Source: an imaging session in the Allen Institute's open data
# Inhibitory neurons in the visual cortex of a resting mouse ring at 5 Hz, and the stimulus shifts the tempo

When this mouse sat still and watched a drifting grating, the inhibitory neurons of its primary visual cortex often began to pulse together about five times a second. The pulsing was visible in single trials and recruited nearly every cell at two depths a quarter of a millimetre apart. It was absent when the animal moved and almost absent during a long grey screen. Its tempo arose in the brain, but the stimulus could shift it, from about 4.4 Hz for a faint grating to 5.9 Hz for a strong, fast one.

The same cells held a second surprise. Inhibition is usually expected to grow with sensory drive. Here, fast high-contrast gratings lowered the activity of almost nine in ten inhibitory cells.

## The circuit and the experiment

Inhibitory neurons are a minority in cortex, but they govern when and how strongly the excitatory majority fires. Parvalbumin cells deliver fast inhibition near the cell body. Somatostatin cells inhibit dendrites. VIP cells mainly inhibit other inhibitory cells, and neurogliaform cells spread slow inhibition through the top layers. In this seven-month-old female mouse, the fast calcium indicator jGCaMP8s was targeted to inhibitory neurons as a whole. The recording therefore mixes these classes and cannot name the class of any cell.

Two planes, each 400 µm across, were imaged together 43 times a second for 63 minutes. The shallow plane, 89 µm down near the border of layers 1 and 2, gave 67 cells. The deep plane, at 337 µm and probably near the top of layer 4, gave 53. Between the cells lies the neuropil, a mesh of labelled axons and dendrites whose glow reports the pooled activity of the inhibitory network. Activity is given as a percentage of baseline fluorescence.

The mouse had no task. It stood on a wheel and saw 1,093 gratings, each for two seconds with a one-second gap, drifting in one of eight directions. Two blocks varied contrast from 5% to 80% at a drift rate of 1 Hz, meaning one light and dark cycle per second. Two others varied drift rate from 1 to 15 Hz at 80% contrast. Six minutes of grey screen divided the session in half. The mouse ran hard for about four minutes and then mostly rested, giving 889 still trials and 135 trials with clear movement.

The logged grating times ran 20 seconds early, and the logged conditions were only numbered. Both timing and labels were inferred with the help of the neural responses, with contrasts assumed to be numbered in rising order. Compass directions remain nominal.

## 1. The rhythm needs both a stimulus and a still animal

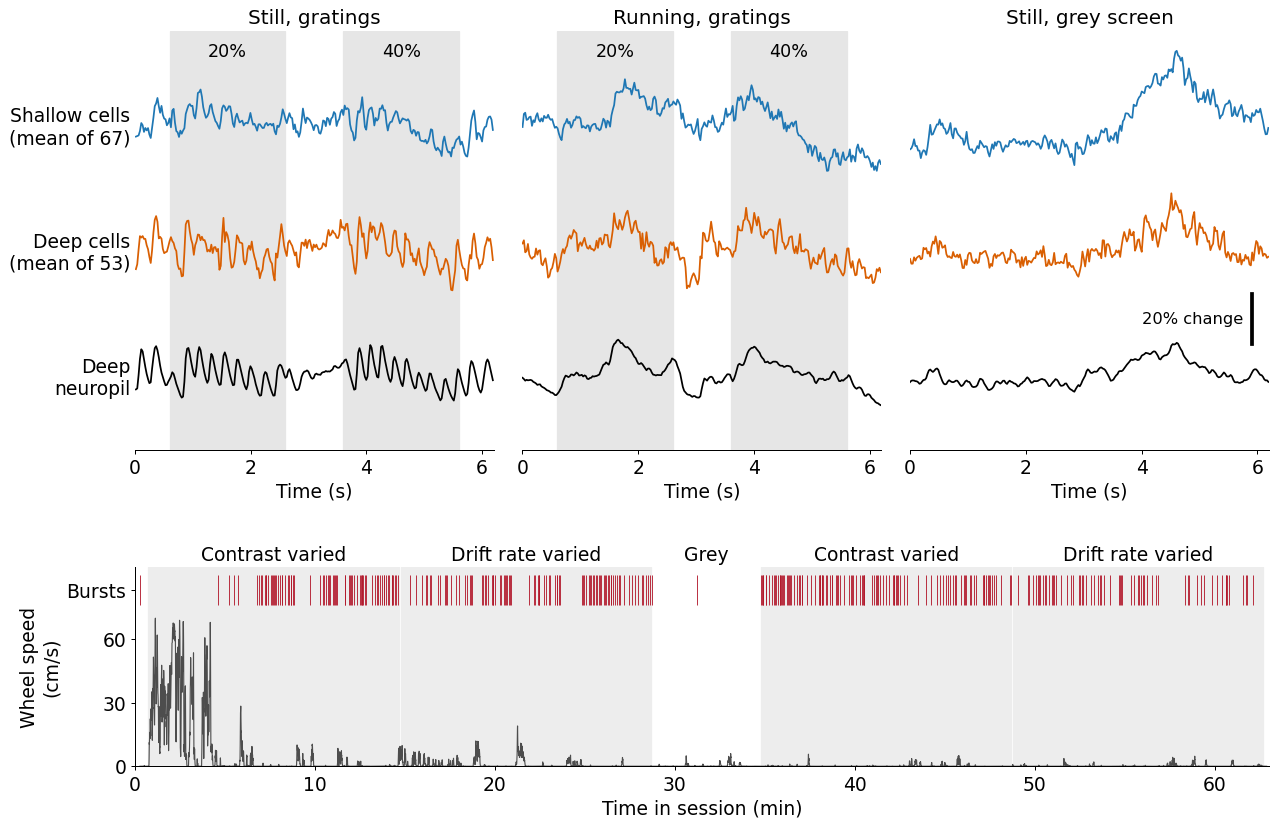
The upper panels show a strong example of the rhythm, the same contrasts during running, and a stretch of grey screen. The lower panel marks every burst in the session, a burst being a run of at least five sharp pulses in the deep neuropil.

The network produced 339 bursts. A typical one had seven pulses, lasted 1.3 seconds and ran at 4.8 Hz, with the deep neuropil swinging by 12% on each cycle. Bursts filled at least a third of the grating on 32% of still trials. They did so on none of the 135 moving trials, where about 46 would have been expected. This was more than an effect of the opening run, since 71 of those trials came later.

Stillness alone was not enough. With the mouse at rest, bursts occupied 22% of grating time but only 0.4% of the long grey period, which held a single burst. None appeared on the 27 occasions when a grating was skipped. A grating's disappearance could ring the network briefly, however: two or three pulses at about 4 Hz followed roughly 60% of still trials with the slowest 80% grating. Brain motion is an unlikely cause: the pulses came when the wheel was still, brightened cells and neuropil together, and followed the details of the stimulus.

Other work has described visually evoked 3–5 Hz oscillations in the membrane potential of mouse visual cortex neurons (Einstein and colleagues, 2017), and similar ringing in inhibitory cells after a grating ends (Haziza and colleagues, 2025). Such rhythms have been tied to the loop between thalamus and cortex (Nestvogel and McCormick, 2022). The bursts here are probably the inhibitory side of that rhythm. A plausible mechanism is that thalamic cells, relatively hyperpolarised at rest, answer each wave of inhibition with a rebound burst, and that movement depolarises them out of this mode.

The match is imperfect. Einstein and colleagues found their oscillation at both high and low arousal, whereas movement excluded this one. Familiar stimuli are also known to evoke 5 Hz oscillations (Gao, Lim and Chubykin, 2021), yet an hour of repetition did not strengthen these. Bursts came on 38%, 38%, 37% and 19% of still trials across the four blocks. Familiarity from earlier days could still matter.

## 2. The grating tunes the rhythm without dictating it

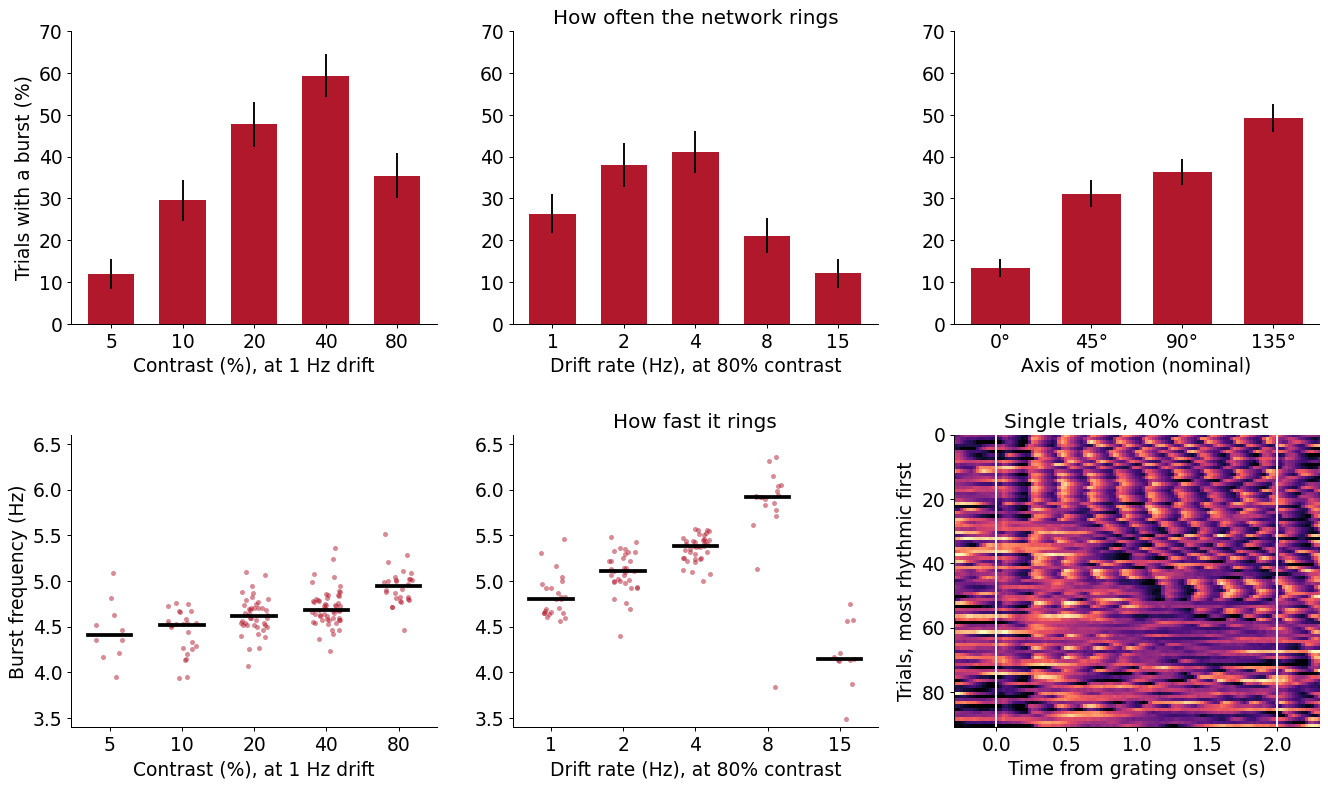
The top row shows how often each kind of grating set off a burst in the still mouse. Below, each dot is the frequency on one trial, and the image shows deep neuropil brightness on single trials.

Moderate stimuli were the best triggers. Bursts occurred on 12% of trials at 5% contrast, rose to 59% at 40% contrast and fell back to 35% at 80%. Among drift rates, 4 Hz was most effective (41%) and 15 Hz least (12%).

Frequency followed a different rule. It climbed with every step of contrast, from 4.4 to 4.9 Hz. It also climbed with drift rate: gratings at 1, 2, 4 and 8 Hz produced rhythms of 4.8, 5.1, 5.4 and 5.9 Hz. The network was therefore not copying the passing bars. An eightfold change in the stimulus moved its tempo by less than a quarter, and a 4 Hz grating failed to pull it to 4 Hz. At 15 Hz the trend broke, and the 11 rhythmic trials ran at only about 4.2 Hz.

These tempos were precise. For a given contrast and drift rate, the middle half of trials usually spanned only 0.2 to 0.3 Hz. The 8 Hz grating gave 5.9 Hz in both halves of the session, and the shallow cells showed the same progression as the deep ones.

Orientation mattered too. Motion along one axis, nominally horizontal, evoked bursts on 13% of trials, against 31%, 36% and 49% for the other three. The ranking held in both halves of the session and was not mirrored in wheel movement. Its cause is unknown, and unmeasured eye movements are one candidate.

The behaviour resembles that of an oscillator whose silent phase shortens as steady excitation grows. On that guess, stronger input hastens each recovery until, at the highest drive, it tends to hold the loop out of oscillation altogether. The slow tempo at 15 Hz would follow if such fast gratings supply less drive, although they suppressed nearly as many cells as 8 Hz gratings did.

## 3. Nearly all cells pulse together, and the deep ones pulse hardest

Of the 120 cells, 115 were locked to the rhythm more tightly than time-shifted controls allowed. Stray light from the neuropil does not explain all of this. In 101 cells the pulse was reliably larger in the cell body than in the tissue around it, though in the deep plane only by about a tenth. The median deep cell swung by 12% per cycle and the median shallow cell by 5%. With the surrounding glow fully subtracted, the values were 9% and 5%.

No sizeable group of cells pulsed out of turn. Allowing for the microscope's sweep time, nine in ten of those 101 cells had their average peak within a window of 20 to 40 ms, at most a fifth of a cycle. The wider figure applies with the shared glow fully subtracted, and the cells' order then partly repeated between the two halves of the session (correlation 0.64). The deep neuropil led the shallow by about 6 ms, but a lead among the cell bodies themselves was uncertain. Brighter cells also tended to lag, so some of this order may reflect calcium handling instead of spike timing.

Depth also shaped the first response to a high-contrast grating. Within about 120 ms, 21 of 53 deep cells gave a brief pulse, against 7 of 67 shallow cells (14 against 4 with the glow fully subtracted). The network then dipped, reaching a trough near 190 ms, and rebounded near 280 ms, about one cycle after the first pulse. At 5% contrast the first pulse was missing, and activity rose only after about 300 ms.

Thalamic axons are known to end densely in layer 4 and to excite parvalbumin cells there strongly. A shared volley entering at that depth would explain the early, large deep response. One guess is that during a burst common input, from the thalamus or from local excitatory cells, overwhelms the inhibition that the cell classes exert on one another.

## 4. Fast, strong gratings turn inhibitory cells down

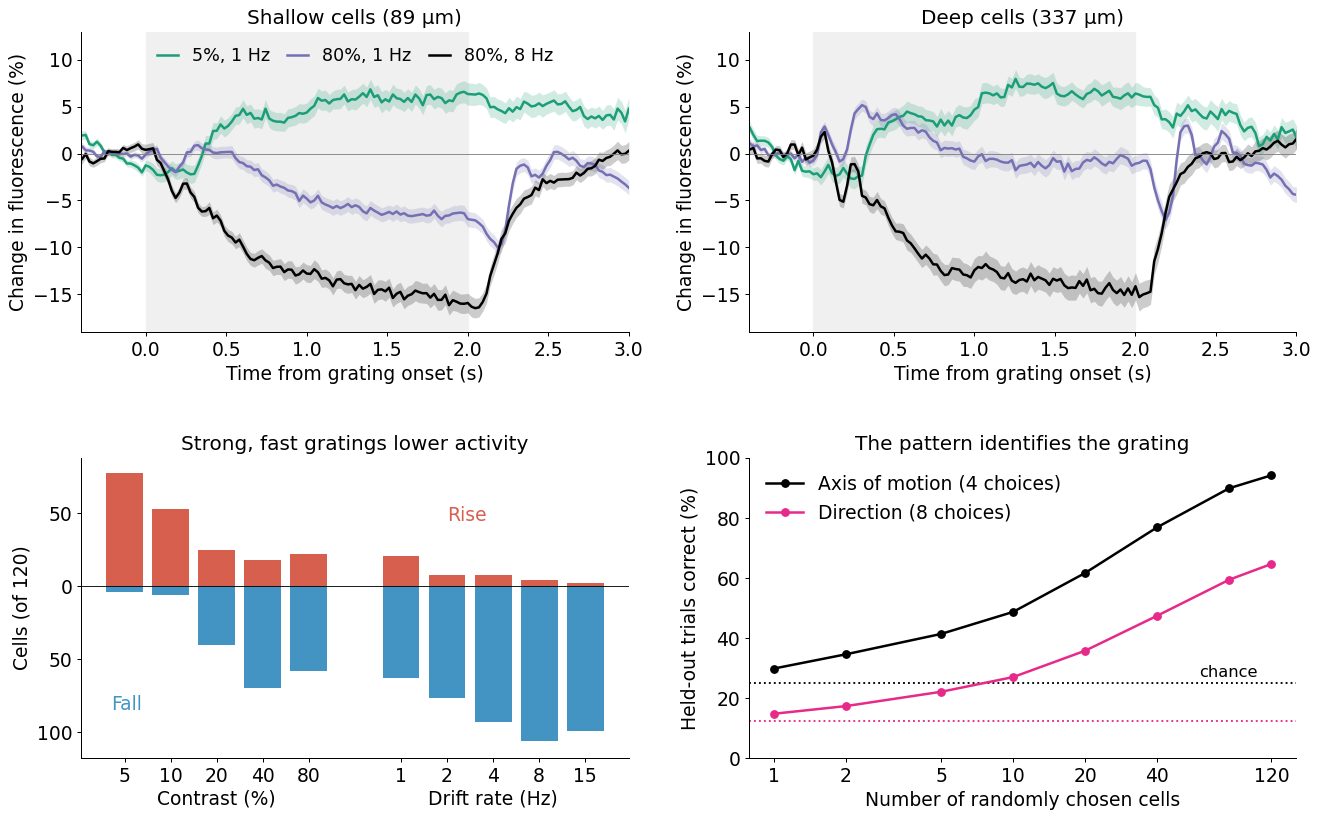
The upper panels show mean responses in the still mouse. The lower left panel counts cells whose sustained activity rose or fell reliably from its level just before the grating.

At 5% contrast, 78 cells rose and 4 fell. By 20% contrast, falling cells outnumbered rising ones. At 80% contrast and 1 Hz the depths differed: in the contrast blocks, 43 shallow cells fell and 9 rose, while deep cells split evenly, 15 to 13. In the drift blocks the same grating tipped the deep cells towards falling too. At 8 Hz, 106 of 120 cells fell and only 4 rose, and mean activity dropped by 13% of baseline at both depths. Even taking each direction separately, only 10 cells were excited by any 8 Hz grating.

The rise at low contrast needs caution. Cells also crept upward when a grating was skipped, probably recovering from the previous one, and only 26 cells clearly exceeded that recovery. The suppression is much firmer. Mean activity stood 30% above baseline during the long grey period, 25% during the faintest gratings, 17% at 80% contrast and 8% at 8 Hz. The gap between grey and faint gratings depended on state, and vanished during the slow waves described below.

With the surrounding glow fully subtracted, 96 cells still fell at 8 Hz. Activity recovered halfway within 0.2 to 0.3 seconds of the grating's end, which is quick for an artefact of blood flow. The drop was also present on the 19 moving trials with the two fastest gratings. Nor was it a by-product of the rhythm: fast gratings lowered activity by 13% on trials without a burst and by only 6% on trials with one.

VIP cells are known to favour low contrast and to be suppressed by high contrast, while somatostatin cells favour high contrast (Millman and colleagues, 2020). That could explain much of the shallow plane. It explains the deep plane less well, because parvalbumin and somatostatin cells should be common there, and those that responded to gratings were almost always excited in the study by Bugeon and colleagues (2022). Their gratings were slow and lasted half a second, however, and deep cells here also rose at first to slow gratings.

One candidate is a network effect. Large stimuli can reduce both the excitation and the inhibition that cortical cells receive (Ozeki and colleagues, 2009; Adesnik, 2017). When inhibitory cells draw most of their drive from their excitatory neighbours, quieting those neighbours quiets them too. Alternatively, sustained fast gratings may simply reduce the input reaching this patch of cortex. This session cannot separate the two.

## 5. Weakly tuned cells together identify the grating

Most single inhibitory cells said little about direction. For gratings of at least 20% contrast drifting at up to 4 Hz, 89 cells responded differently to different directions, but direction explained only 4% of the median cell's trial-to-trial variance.

Together they said a great deal, as the lower right panel above shows. A linear readout tested on held-out trials named the axis of motion, one of four, on 49% of trials from 10 random cells, 77% from 40 cells and 94% from all 120. Each depth alone exceeded 80%. The exact direction, one of eight, was right on 65% of trials, and 84% of the errors named the opposite direction. These cells mainly signal the orientation of the bars.

The information lay in the pattern across cells, since their mean activity gave only 32% for axis, against 25% by chance. The neuropil around the cells gave 75% or more, depending on the readout, but subtracting it fully left the cells at 94%.

The pattern was robust to weak stimuli. Trained and tested at a single contrast, the readout found the axis on 82% of trials at 5% contrast and 90% at 80%. Fast drift hurt more, lowering it to 62% at 8 Hz. The rhythm did not drown the signal. On trials with and without bursts, axis was read at 97% and 91%, and direction at 62% and 66%.

Probably each inhibitory cell pools many excitatory neighbours and inherits a small bias from them. The rhythm moves nearly all cells in the same direction at once, so it leaves the differences between them largely intact.

## 6. Two sets of cells trade places as the mouse rests

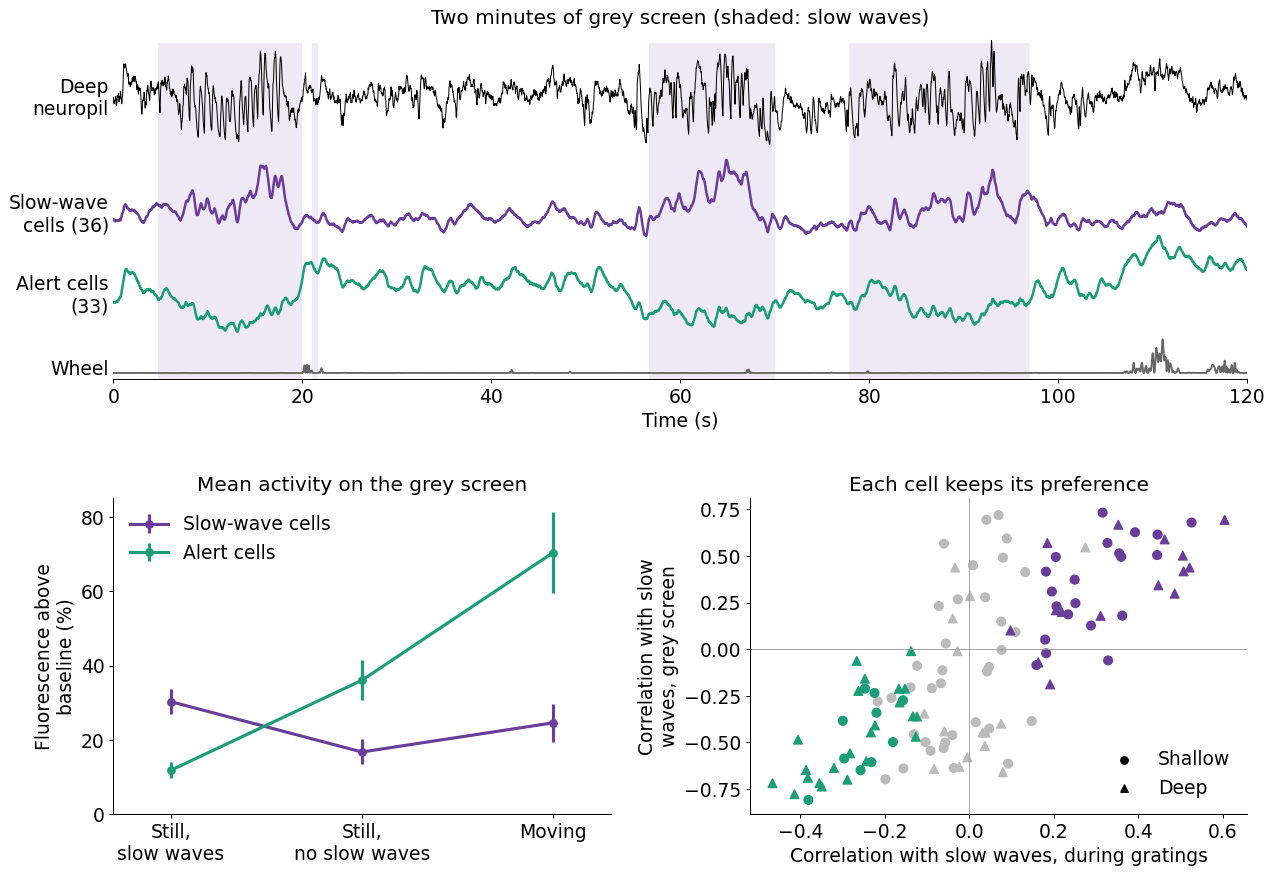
A second, slower pattern emerged as the session wore on. The network fell into episodes of large, irregular waves at roughly 1–3 Hz, typically lasting 18 seconds. These filled 10% of the time before the grey period and 38% after it. They look like drowsiness, although without pupil or electrical recordings that is a guess. Unlike the 5 Hz bursts, they needed no stimulus, as the top panel shows. Gratings evoked bursts about as often inside these episodes as outside.

During the grating blocks, 36 cells became more active as slow waves grew, and 33 became less active. Call them slow-wave cells and alert cells. They are the two ends of a continuum and were mixed at both depths: 21 of the slow-wave cells and 10 of the alert cells were shallow.

The grey period gave an independent test, and 64 of these 69 cells kept their preference. When slow waves arrived, slow-wave cells rose from 17% to 30% above baseline, while alert cells dropped from 36% to 12%. During the few seconds of movement, alert cells reached 70%. Opposite changes in intermingled cells, reversing within seconds, are hard to attribute to a drifting focus.

The same division appeared in the cells' slow shared variability. On repeats of a grating in the still mouse, pairs within either set fluctuated together, with correlations of 0.36 and 0.38, while pairs across sets were slightly opposed, at −0.09. The opposition vanished when only changes within a trial were counted. Depth mattered much less, with average correlations of 0.17 to 0.18 within a plane and 0.14 between planes. Movement was somewhat easier to read than the stimulus: ten random cells ranked a moving trial above a still one 92% of the time, against 82% for two gratings at right angles.

Bugeon and colleagues found that such state preferences follow molecular identity. Most VIP cells favoured running, while putative parvalbumin basket cells and some somatostatin cells favoured synchronised rest and locked more strongly to its spontaneous oscillation. Similarly, slow-wave cells here pulsed harder during 5 Hz bursts than alert cells did: 15% against 9% in the deep plane, and 6% against 2.5% in the shallow one. Different sensitivity to arousal signals such as acetylcholine is a likely cause. Even so, the axis of a grating was read on 94% of slow-wave trials, no worse than at other times.

## What this circuit appears to do

In this one mouse and one session, the inhibitory network carried several things at once. The animal's state shaped which cells were most active. Contrast and drift rate set the overall level, mostly by lowering it. Small differences between cells held the grating's orientation through all these changes of state. And when a stimulus met a resting cortex, the cells often gathered their activity into shared pulses about 200 ms apart.

Calcium is an indirect measure of spiking, and neither excitatory cells nor the thalamus were observed. If the thalamic explanation is right, relay cells in such a mouse should burst at the same stimulus-dependent tempos, and stop when it moves.

